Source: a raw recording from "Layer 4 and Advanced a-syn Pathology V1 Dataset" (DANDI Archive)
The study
Alpha-synuclein preformed fibrils, which seed Lewy-like aggregates, were injected into mouse primary visual cortex (V1). Neuronal calcium was then imaged there in vivo, in layer 4 (Scnn1a-Cre:GCaMP8s mice, 3-6 months after injection) and at an advanced stage (Thy1-jRGECO1a mice, 11-13 months). The files do not say which mice got fibrils and which, if any, were controls.

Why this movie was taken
It is one of many recordings in the collection, not chosen for what it shows. It is a two-photon run in V1 of live Thy1-jRGECO1a mouse 1226, 11 months after injection, labelled DG (read as drifting gratings); stimulus times are not stored. jRGECO1a is a red calcium indicator in excitatory neurons, brighter when they fire; it does not label aggregates. Left: fluorescence, fixed contrast. Right: same field, rise above each pixel's 30th percentile in this clip, black 0% to white +75%; fine speckle is noise, embossed edges are tissue motion, dim pixels are damped. The clip is a 59.6 s excerpt (raw frames 624-1223 of 1500), 150 frames about 0.4 s apart, each averaging 4 raw frames, rigidly aligned (shifts up to 7 px) and smoothed in time and space, so brief events are blurred. Bleaching is not corrected. Scale not recorded; the picture may be rotated or mirrored.

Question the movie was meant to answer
During a visual stimulation run, does calcium fluorescence in V1 excitatory neurons change, and if so where, when and how strongly?

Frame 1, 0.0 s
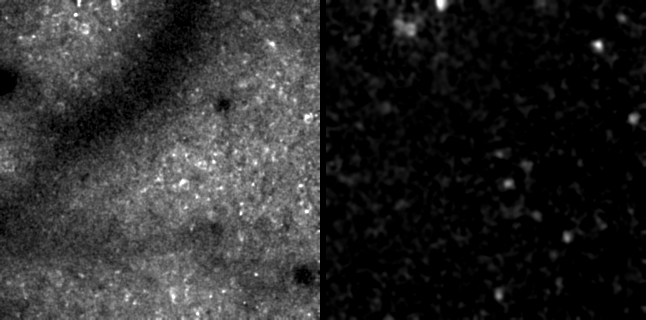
This is the excitatory network of mouse V1, filmed through jRGECO1a, which brightens when spikes open voltage-gated calcium channels and calcium enters the cell. The diffuse glow between cells is neuropil, the packed dendrites and axons. The small rings are cell bodies, dark in the centre because the indicator carries a nuclear export signal [PMC4846379]. The many bright spots only about a third as wide as a ring are probably mostly indicator trapped in lysosomes, which does not report calcium [PMC4846379]. Blood carries no indicator, so the broad dark band is probably the shadow of a vessel lying above, and the round dark holes are probably vessels crossing the plane.

In healthy mouse V1, many of these cells fire to particular orientations or directions of a drifting grating, so each stimulus recruits a sparse, changing subset. Alpha-synuclein aggregates could disturb that balance, but they are unlabelled here and this mouse's treatment is unknown.

At the start the network is sparsely active. About ten compact, soma-sized sites stand above their own low baseline, strongest at the tissue edge beyond the vessel band and in a few scattered cells on the other side, while the neuropil stays near baseline. These cells have probably fired recently, but whether a grating drove them cannot be told, since stimulus times are missing and one frame shows no time course.

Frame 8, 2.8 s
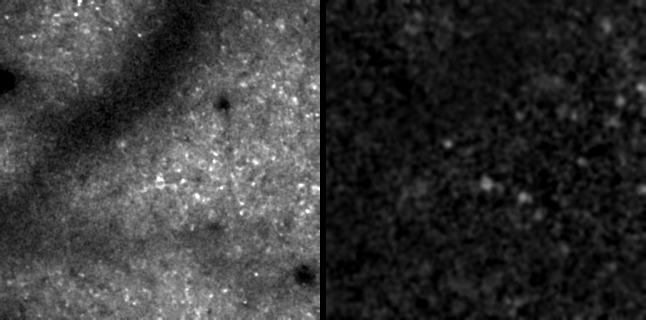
The active subset has turned over: the first cells fall quiet and different neurons take their place. Most of the starting sites, including those beyond the vessel band, fade over roughly 0.4-1.6 s, as expected when spiking stops, calcium is pumped out and jRGECO1a releases it. One mid-field cell instead brightens to a peak near 1.2 s, is still raised at 2.0 s and is lost by 2.4 s. The half-decay measured in V1 of Thy1-jRGECO1a lines is only 0.11-0.18 s [PMC6181368], so this cell probably fired a train, although time smoothing stretches it.

From 2.4 s another handful rises: two near that cell, one close to the vessel band and several toward the far side. Neuropil brightens only faintly, to about 6% above baseline by 2.8 s, so there is no strong network-wide surge. The handover would suit a change of grating, but spontaneous firing fits equally well without stimulus times. The rings, processes and steady spots keep their places throughout, so these are cells changing their calcium and not different structures drifting into focus.

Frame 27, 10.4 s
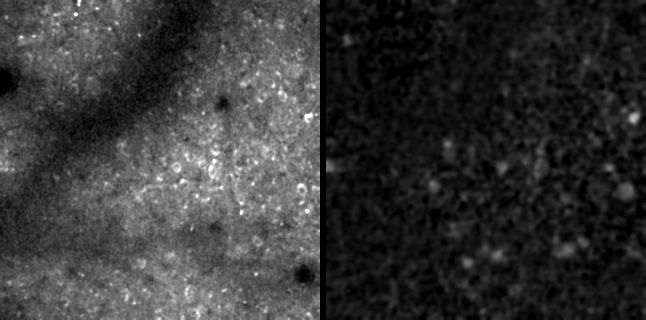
The excitatory cells keep firing in short, sparse bouts, with a lull between two of them. At 4.0 s a cell at the tissue edge beyond the vessel band gives one of the strongest rises so far, near the display ceiling, then is back near baseline by 5.2 s, so it probably fired a brief burst. A ring-shaped mid-field soma is raised at 4.0 and 5.2 s and falls quiet with nearly all the others at 6.4 s.

At 7.2 s a new group lights up together: a cell near the tissue edge on the far side, which stays strong to 8.0 s, one beside the vessel band, and several mid-field somata. The first ring-shaped soma is active again at 8.0 s, so the same neuron is recruited twice. After these fade, one mid-field ring that had joined at 7.2 s jumps to near the ceiling at 9.6 s, is weaker at 10.0 s and is faint by 10.4 s, keeping its outline throughout; this fits two separate bursts.

Neuropil rises weakly with these bouts, to about 7% above baseline at 7.2 and again at 10.0 s, so some input is probably shared across the tissue. A repeated grating or recurrent spontaneous drive could both do this.

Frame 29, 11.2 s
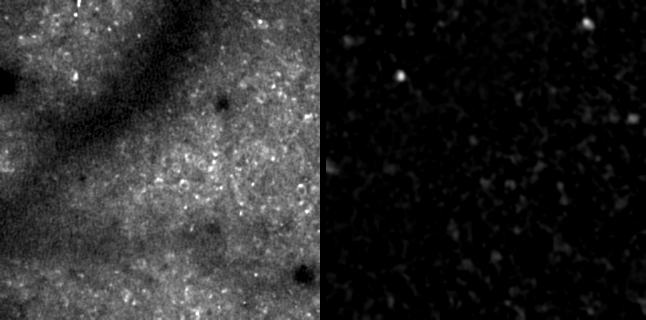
The network falls toward silence: most cells stop firing, the neuropil loses calcium signal, and a few neurons begin firing as it does. The scattered cells of 10.4 s weaken together at 10.8 s and are mostly near baseline by 11.2 s, while a soma-sized site near the tissue edge on the far side fades more slowly. The whole field dims by about 9% from its level at 10.0 s.

Two other compact sites, one beyond the vessel band and one in the far tissue, are barely raised at 10.8 s and then become the strongest in the field. The one beyond the band is a crescent-shaped soma with a dark nucleus whose faint outline was already present, so its brightening is probably a real spike burst. The processes, vessel holes and steady spots all stay where they were, and the mid-field ring of 10.0 s has only returned to its dim resting outline. A shift of focus is therefore a poor explanation. The dimming fits a drop in shared synaptic input to the neuropil, and the opposite behaviour of these two cells suggests they answer to a different moment of whatever drives the tissue.

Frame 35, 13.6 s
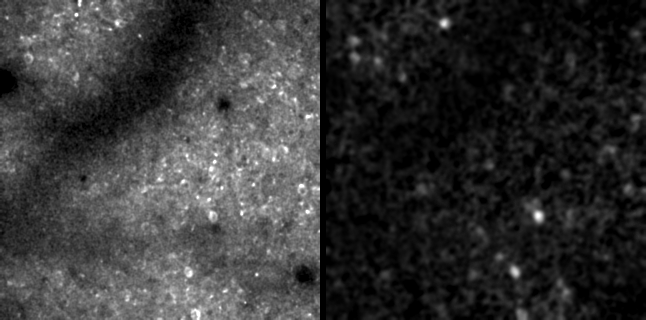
The neuropil passes through a trough and then recovers, with a new set of neurons joining as it rises. From 11.6 to 12.4 s nearly the whole field sits at or below baseline except the two compact sites. The far-tissue site fades by 12.8 s; the one beyond the vessel band stays strong until then but is faint by 13.2 s. Its crescent and dark nucleus remain visible after the signal has gone, as expected when a neuron stops spiking and clears its calcium. Nearly 2 s near its peak suggests a sustained train.

From 12.8 s two somata brighten, one mid-field and one near the tissue edge, joined by a cell beyond the vessel band that is strong at 13.6 s. The mid-field one sharpens from a dim ring into a bright ring in the same place, which favours burst firing. A field-wide haze rises with them, about 14% between 12.0 and 13.6 s, while the steady lysosome-like spots and processes keep their positions. Shared synaptic input recruiting dendrites and axons across the field is the likeliest source. It could be visual, but one rise without stimulus times does not show that.

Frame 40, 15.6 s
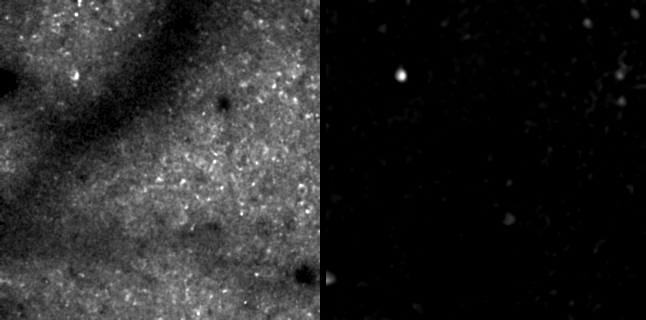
The excitatory network hands its activity from one small group of neurons to another, then falls almost silent. The mid-field and near-edge somata fade from 14.0 s; the mid-field one declines stepwise to a dim ring, as falling calcium would.

Meanwhile a cell toward the far tissue edge is strong at 14.0 s, at the ceiling from 14.4 to 14.8 s and faint by 15.6 s, consistent with a short spike train followed by calcium clearance. A smaller site beside it peaks with it at 14.4 s, as does a ring-shaped soma farther along the edge. At 15.2-15.6 s one cell beyond the vessel band brightens sharply. It is the same crescent-shaped soma that was active at 11.2-12.8 s, so this neuron has now fired twice, both times as the rest of the tissue went quiet.

The field-wide haze peaks at 14.0-14.4 s and is gone by 15.6 s, a fall of about 13% that leaves the anatomy unchanged. Shared neuropil input subsiding is the best fit. The crescent cell's repeated timing against the haze suggests a stimulus or network cycle, though two repeats are few.

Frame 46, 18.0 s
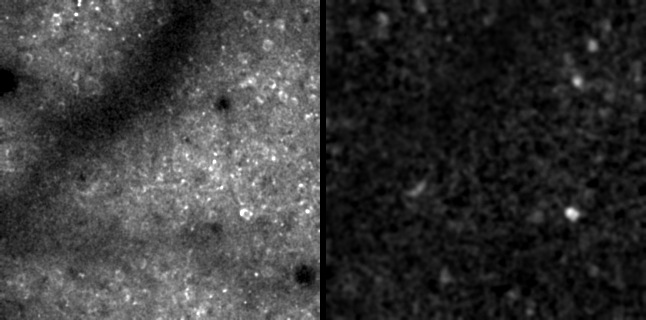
The excitatory network passes through a near-silent spell, then recruits a few new neurons as a weak rise spreads through the tissue. The crescent-shaped cell beyond the vessel band loses its signal steadily between 15.6 and 16.4 s, as expected when spiking stops and calcium is cleared. At 16.0 s almost nothing else stands above its baseline.

The haze returns at 16.8 s and strengthens until 18.0 s, when the field is about 18% brighter than in the trough. Meanwhile a mid-field soma beside a persistent bright spot goes from barely raised at 17.2 s to strong at 17.6 s, and stays so at 18.0 s. Its fast rise as a bright ring, while nearby spots hold their places, favours a real spike burst. Two cells toward the far tissue follow, faint at 17.6 s and stronger at 18.0 s, with a weaker crescent-shaped site near the vessel band.

The rise reaches both sides of the vessel band and leaves rings, processes and spots where they were, so it is more likely shared synaptic input activating neuropil than tissue movement. In mouse V1, drifting gratings evoke neuropil signals that are coherent over at least 200 µm [PMC5519560], but whether a grating did so here is not recorded.

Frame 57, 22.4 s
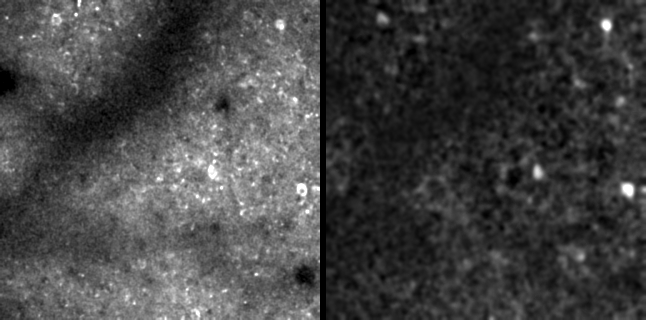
The excitatory network moves through several small groups of neurons, one of them used twice, while the neuropil signal comes and goes. The haze peaks at 18.4 s, when the mid-field soma is already fading. By 18.8 s a cell in the far corner tissue and another toward the far side are strong; both weaken or disappear by 19.6 s. The corner cell is quiet at 20.8-21.6 s, then strong again in the same place at 22.4 s.

An elongated mid-field cell jumps to near the ceiling by 20.8 s and is still raised at 22.4 s, slightly weaker, suggesting sustained firing rather than one brief burst. A ring-shaped cell beyond the vessel band fires at 21.6-22.0 s and is already weaker at 22.4 s. A ring-shaped soma near the far tissue edge, faintly outlined at 21.6 s, brightens sharply by 22.0-22.4 s, which favours calcium entry.

The haze sinks to a minimum near 21.2 s and returns at 22.0-22.4 s as the strongest so far, on both sides of the vessel band and more so on the far side. With peaks at 14.0-14.4, 18.4 and 22.4 s it repeats about every 4 s, and the corner cell repeats at a similar interval. The anatomy does not change with it, so this is probably rhythmic synaptic input, as a grating cycle would produce.

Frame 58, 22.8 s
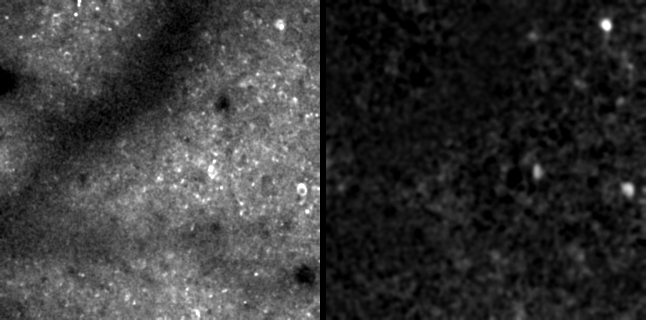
Three excitatory neurons outlast the broader signal around them, so their activity separates from the haze. The near-edge soma and the elongated mid-field cell dim but keep their places and outlines, as expected if spiking has slowed and calcium is being cleared faster than it enters. The far-corner cell stays strong, so it probably fired a larger burst or is still firing.

The haze drops to about half within 0.4 s, while these somata keep much of their signal. Neuropil calcium can fall this fast when shared input is brief, because the indicator's half-decay in Thy1-jRGECO1a mice is well under 0.4 s [PMC6181368]. The ring-shaped cell beyond the vessel band, already fading at 22.4 s, returns to the faint outline it had before it fired, so it fell quiet where it was. With the rest of the anatomy also unchanged, the falling haze looks like the end of one neuropil event, which leaves the roughly 4 s rhythm intact.

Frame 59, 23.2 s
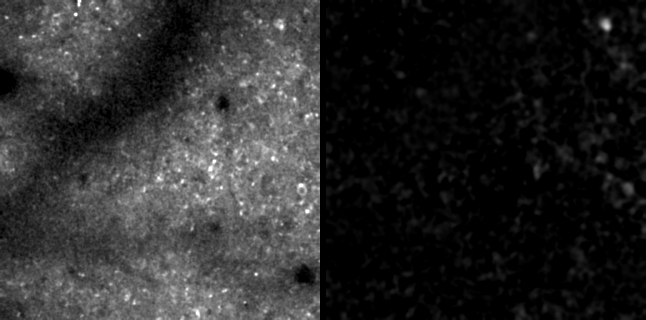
The three neurons that outlasted the haze are now losing their signal too, and the excitatory network returns toward silence. The near-edge soma falls from strong to faint within about 0.4 s, yet its ring and dark centre stay in place. That favours real calcium clearance after spiking stopped. The far-corner cell dims as well but remains the strongest in the field, so it probably fired more or stopped later.

The elongated mid-field cell drops to a faint streak. With its cytoplasm no longer bright, an oval outline dotted with small steady spots shows through, so its loss is also best read as falling calcium. Those spots are probably indicator trapped in lysosomes, which stays bright whether or not the cell fires.

Most of the surrounding neuropil sinks to or below its own baseline, and the dark vessel holes keep their places. This is probably shared input ending rather than a change of depth. No new cell clearly takes over, as the weak patches near the edge soma barely exceed background.

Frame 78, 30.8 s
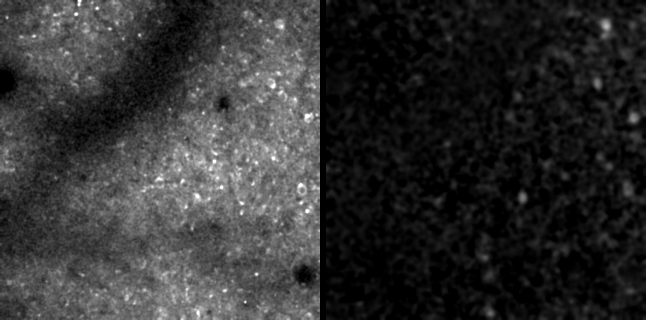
The excitatory network runs through several sparse groups, and its neuropil signal rises and falls twice around a deep trough. At 24.4 s a small cluster beyond the vessel band and a far-tissue cell rise strongly, then mostly fade by 25.6 s, as spike bursts would. The haze returns weakly at 26.0-26.4 s, about 4 s after its last peak, and a cell near the far tissue edge fires with it.

At 27.2-27.6 s the crescent-shaped cell beyond the band, last active at 15.2-16.0 s, brightens again as everything else goes quiet. At 28.0 s the field reaches its dimmest level so far, yet rings, processes and spots all stay visible, so the fall is probably neuropil input withdrawing. The haze rebounds by 29.2 s with several new cells, earlier than a strict 4 s beat would predict.

At 30.8 s the far-corner and edge cells are raised again where they were before. The corner cell has now peaked near 18.8, 22.4-22.8, 26.8 and 30.8 s, a regular recurrence in a soma whose outline stays put. A neuron driven once per stimulus cycle would behave this way, though an internal rhythm could too.

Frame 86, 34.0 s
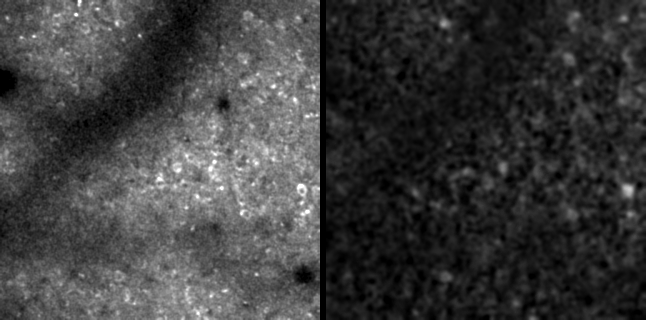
The excitatory network falls nearly silent, then a new sparse group becomes active as a broad signal rises through the neuropil. One mid-field cell peaks at 31.2 s, probably from a spike burst, and by 32.0 s only a small steady spot marks its place. The far-corner soma returns to a faint outline over the same time. These cells fell quiet where they were, since the processes and rings around them have not moved.

After the lull at 32.0-32.4 s, the corner soma's neighbour near the tissue edge, a ring visible all along, brightens strongly by 32.8 s, with weaker mid-field cells joining by 33.2-33.6 s. The near-edge soma active at 22.4 s then brightens sharply within about 0.4 s; its ring was already visible, which favours calcium entry from renewed firing.

The haze builds more slowly, from 32.4 to 34.0 s, and becomes one of the broadest so far. It reaches both sides of the vessel band while the anatomy stays fixed, so shared synaptic input, perhaps visual, is the best explanation. The single cells that fire within it are still few, as expected if each input recruits only neurons tuned to it.

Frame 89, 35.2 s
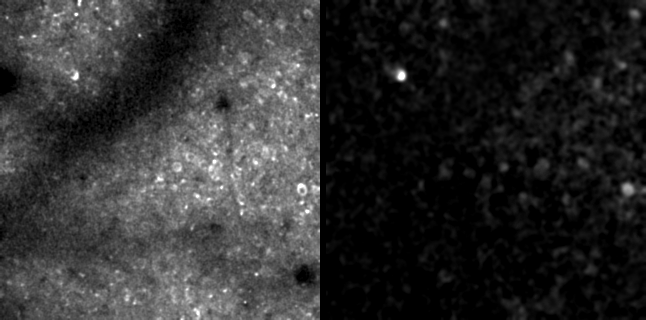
The near-edge soma reaches the peak of its burst and then begins clearing calcium, while a different neuron beyond the vessel band takes over as the strongest. The near-edge cell rises further at 34.4 s, holds through 34.8 s and is clearly weaker by 35.2 s. Its ring and dark centre stay in place, so this looks like a real calcium transient, probably from a short spike train. A smaller soma toward the far side brightens at 34.4-34.8 s and fades alongside it.

The crescent-shaped cell beyond the band is only faintly raised at 34.8 s, then jumps to the display ceiling by 35.2 s. It is the same soma seen firing at 11.2-12.8, 15.2-16.0 and 27.2-28.0 s, its outline is unchanged, and the capillary and process near the mid-field vessel hole hold their positions, so a fresh burst is the likely cause.

The haze is strongest around 34.4 s and largely collapses by 35.2 s, just as this cell starts. Its earlier bouts also came as the neuropil signal fell or sat low. It may respond to a different phase of a repeated stimulus, or be released as inhibition recruited by the shared input fades.

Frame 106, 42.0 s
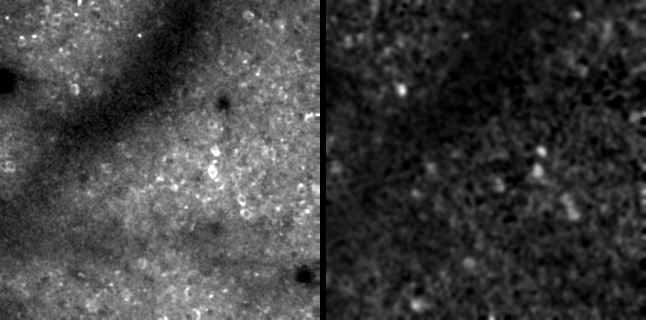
The excitatory network fires through single neurons on a quiet background, then a broad rise coincides with the first real change of tissue plane. Beyond the vessel band, the crescent-shaped cell holds near the ceiling to 36.0 s and is already faint by 36.4 s. A ring-shaped neighbour near the tissue edge, which also fired at 22.0 s, is at the ceiling from 36.0 to 37.2 s; it is weaker at 37.6 s but keeps its ring, as expected when spiking slows and calcium is cleared. Two or three scattered cells are raised then, and almost none at 38.4 s, when the neuropil shows only a faint haze.

At 39.2-40.4 s the crescent cell fires again in the same place, about 4 s after its last bout, and is faint by 40.8 s. The capillary line stays visible through both peaks, which supports repeated spike bursts.

By 42.0 s a different cell beside it is active, mid-field somata stand out and a strong haze covers most of the tissue. The haze comes close to 4 s after the faint one, on both sides of the band, so neuropil input probably drives it. The capillary has faded and paired rings have appeared near its end, however, so some of the newly bright somata may be structures entering focus.

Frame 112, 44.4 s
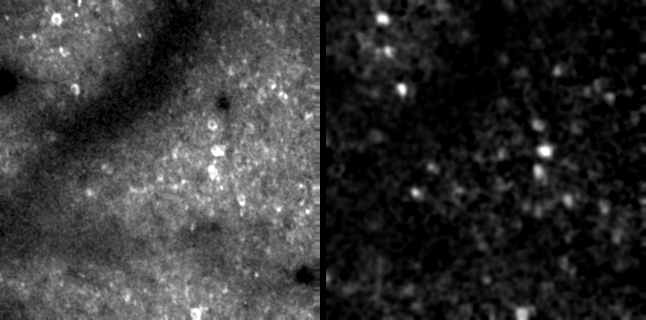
The tissue moves further out of its earlier plane, so much of the apparent burst of active neurons here cannot be read as shared firing. The match to the earlier anatomy, steady until about 41 s, falls to its lowest at 43.2-43.6 s and has only partly recovered by 44.4 s. At 42.8-43.2 s the cell beyond the vessel band loses both its signal and its outline as mid-field rings blur; both return at 43.6 s. Because baselines come mostly from the earlier plane, any brighter structure entering focus looks active.

Some calcium signal is still likely. A ring-shaped neuron in the corner beyond the band climbs from faint to near the display ceiling between 43.6 and 44.4 s. It fired in this place at 36.0-37.2 s, so it is probably firing again, but its outline sharpens as it brightens, which leaves the onset time uncertain. One mid-field bright body changes from a crescent to a blunt block while near the ceiling, so it may not be one soma. Another mid-field site fades after 44.0 s, and a site at the far tissue edge brightens.

The haze peaks at 42.4 s and is much weaker by 44.4 s, which fits a neuropil event ending while the tissue moves.

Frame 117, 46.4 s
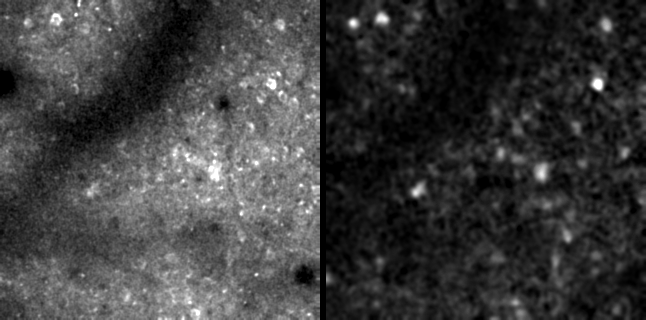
The large active group breaks up cell by cell, and different neurons replace it while the tissue is still settling. The mid-field body that was near the display ceiling holds to 44.8 s, then declines stepwise until it is lost by 46.4 s. The crescent-shaped cell beyond the vessel band and the cell at the far tissue edge fade over a similar period. Calcium clearance would do this, but the plane is also drifting slowly and the mid-field body changes shape as it fades, so loss of focus cannot be excluded. The corner neuron beyond the band stays strong, so it probably fires for longer.

On the other side of the band, one ring-shaped cell peaks at 45.2-45.6 s, and its immediate neighbour then rises from 46.0 s to the ceiling by 46.4 s. Both outlines persist through the exchange, which favours separate firing in adjacent neurons.

The haze builds again at 46.0-46.4 s, about 4 s after its 42.4 s peak, and a fading mid-field site brightens with it. Renewed synaptic input could drive both, but that site now looks like an irregular clump and the mid-field ring above it has faded, so a change of focus may contribute there.

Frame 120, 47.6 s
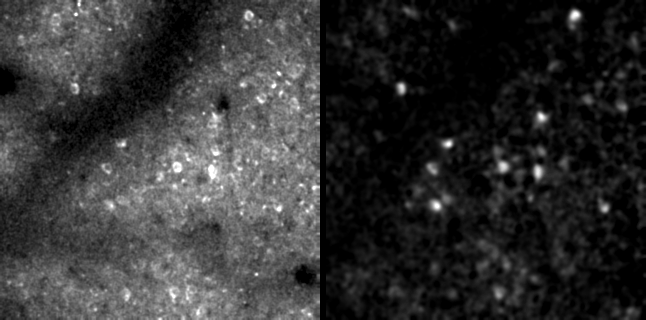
The active group is exchanged almost wholesale between 46.8 and 47.2 s, and this looks mainly like the imaged plane moving to different cells. The corner signals beyond the vessel band vanish as a ring at the tissue edge and several somata just across the band appear together, and a crescent-shaped cell beyond the band stands out again. The anatomy now matches neither the earlier plane nor that of 43-45 s, so this shared onset says little about common visual drive. The crescent cell is the one active from 42.0 s, not its neighbour that fired at 35-40 s, and may owe part of its return to refocusing.

Real firing is easier to argue as the plane settles. From 47.2 to 47.6 s a cell beside the vessel hole and a mid-field ring brighten further, probably from spike bursts, while a previously near-ceiling cell toward the tissue edge fades out with its ring still visible.

The haze peaks at 46.4-46.8 s, about 4 s after the previous peak, and is less than half as strong by 47.6 s. The somata stay bright as it falls, so they outlast this neuropil event.

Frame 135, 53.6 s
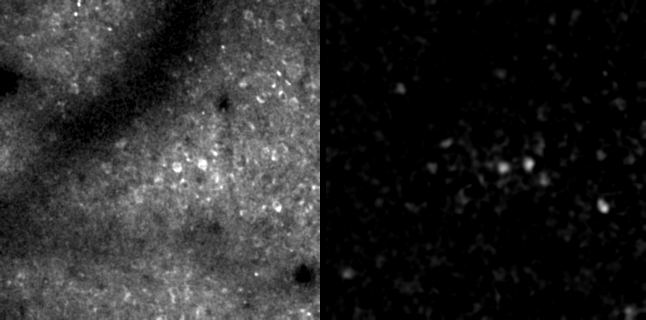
One mid-field neuron stays active while the rest of the excitatory network thins out around it. Its ring is already raised at 47.6 s, is strongest near 49.6-50.4 s, dips at 50.8 s, recovers by 52.4 s and is clearly weaker by 53.6 s. The tissue holds a steady new plane through this time and the ring keeps its outline, so a signal of several seconds favours sustained or repeated spiking. The same soma fired briefly at 7.2 and 9.6 s, so it can also answer with short bursts. The cell beside the vessel hole stays at a plateau from 47.6 to 49.2 s and is gone by 50.4 s, probably after a shorter train.

Other cells take turns: one toward the far edge is at the ceiling at 50.4-50.8 s, with the far-corner cell strong beside that moment, another is strong from 51.6 s and at the ceiling from 52.0 to 52.8 s, and a new soma beside the long-active ring appears at 53.2-53.6 s.

The haze clears by 48.0 s, returns at 50.0-50.8 s and is largely gone by 51.6 s. Its peak at 50.4 s again falls about 4 s after the last one, so brief, rhythmic neuropil input is likely.

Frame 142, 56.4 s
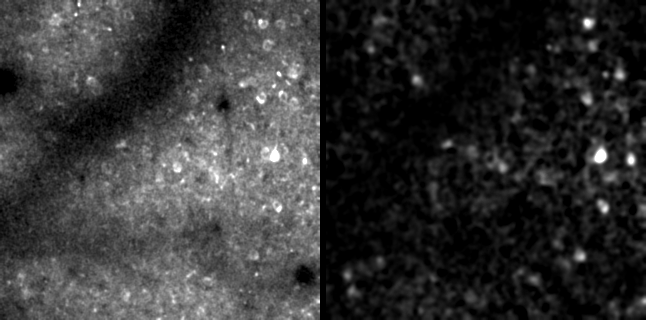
The excitatory network shifts from a small mid-field group to the far-side tissue, where one neuron gives one of the strongest responses of the clip. The mid-field pair, including the long-active ring, fades by 54.0 s and is nearly lost at 54.4 s. Both partly return by 55.6-56.0 s as their rings reappear, while a site near the vessel band comes and goes. The anatomy drifts slightly at 54.4-54.8 s, so a brief depth shift may explain part of that gap.

A far-side soma, still outlined when it dims at 54.4 s, is at the ceiling from 55.2 to 56.0 s and weakens by 56.4 s, which fits a renewed spike burst followed by calcium clearance. The far-corner cell is also active again at 54.8 s, about 4 s after its last bout.

Another far-side neuron, which fired in this place at 50.4 s, climbs steeply from 55.6 s to saturation at 56.0-56.4 s, with a small neighbour rising alongside. Strong firing is likely, but its ring becomes a filled, tapering body with a thin process as the far-side anatomy steps to another plane at 56.4 s, so refocusing probably adds to it. A haze builds from 55.6 s; with the plane moving at the same time, shared input and movement cannot be separated here.

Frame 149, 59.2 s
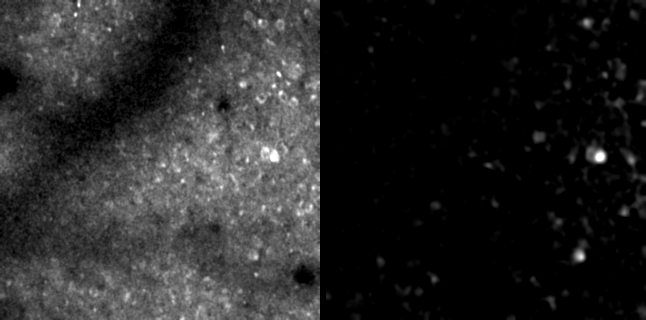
One far-side neuron holds its calcium high while cells around it fall quiet, so it probably fires a long or repeated train rather than one brief burst. Its filled body stays at the display ceiling from 56.4 to 58.8 s and shrinks only slightly by 59.2 s. The tissue keeps the plane it reached at 56.4 s, so later declines are real, but the baseline belongs to the earlier plane; better focus may inflate the rise, and saturation hides its true peak.

The ring-shaped cell touching it brightens at 57.2-57.6 s and then dims with its outline kept, consistent with its own shorter burst, though spill from the brighter cell could add. The small edge neighbour is at the ceiling to 58.0 s, shrinks from 58.4 s and is faint by 59.2 s, while the lower far-side soma is lost by 57.2 s. Another soma deeper in the far-side tissue is strong from 56.8 s, stays so to 58.8 s and is only a little weaker at 59.2 s, so prolonged activity is not confined to one cell.

The haze thins by 57.2 s, returns at 58.4 s and collapses by 59.2 s, a fall of about 11% with the anatomy unchanged. Neuropil input has probably ended.

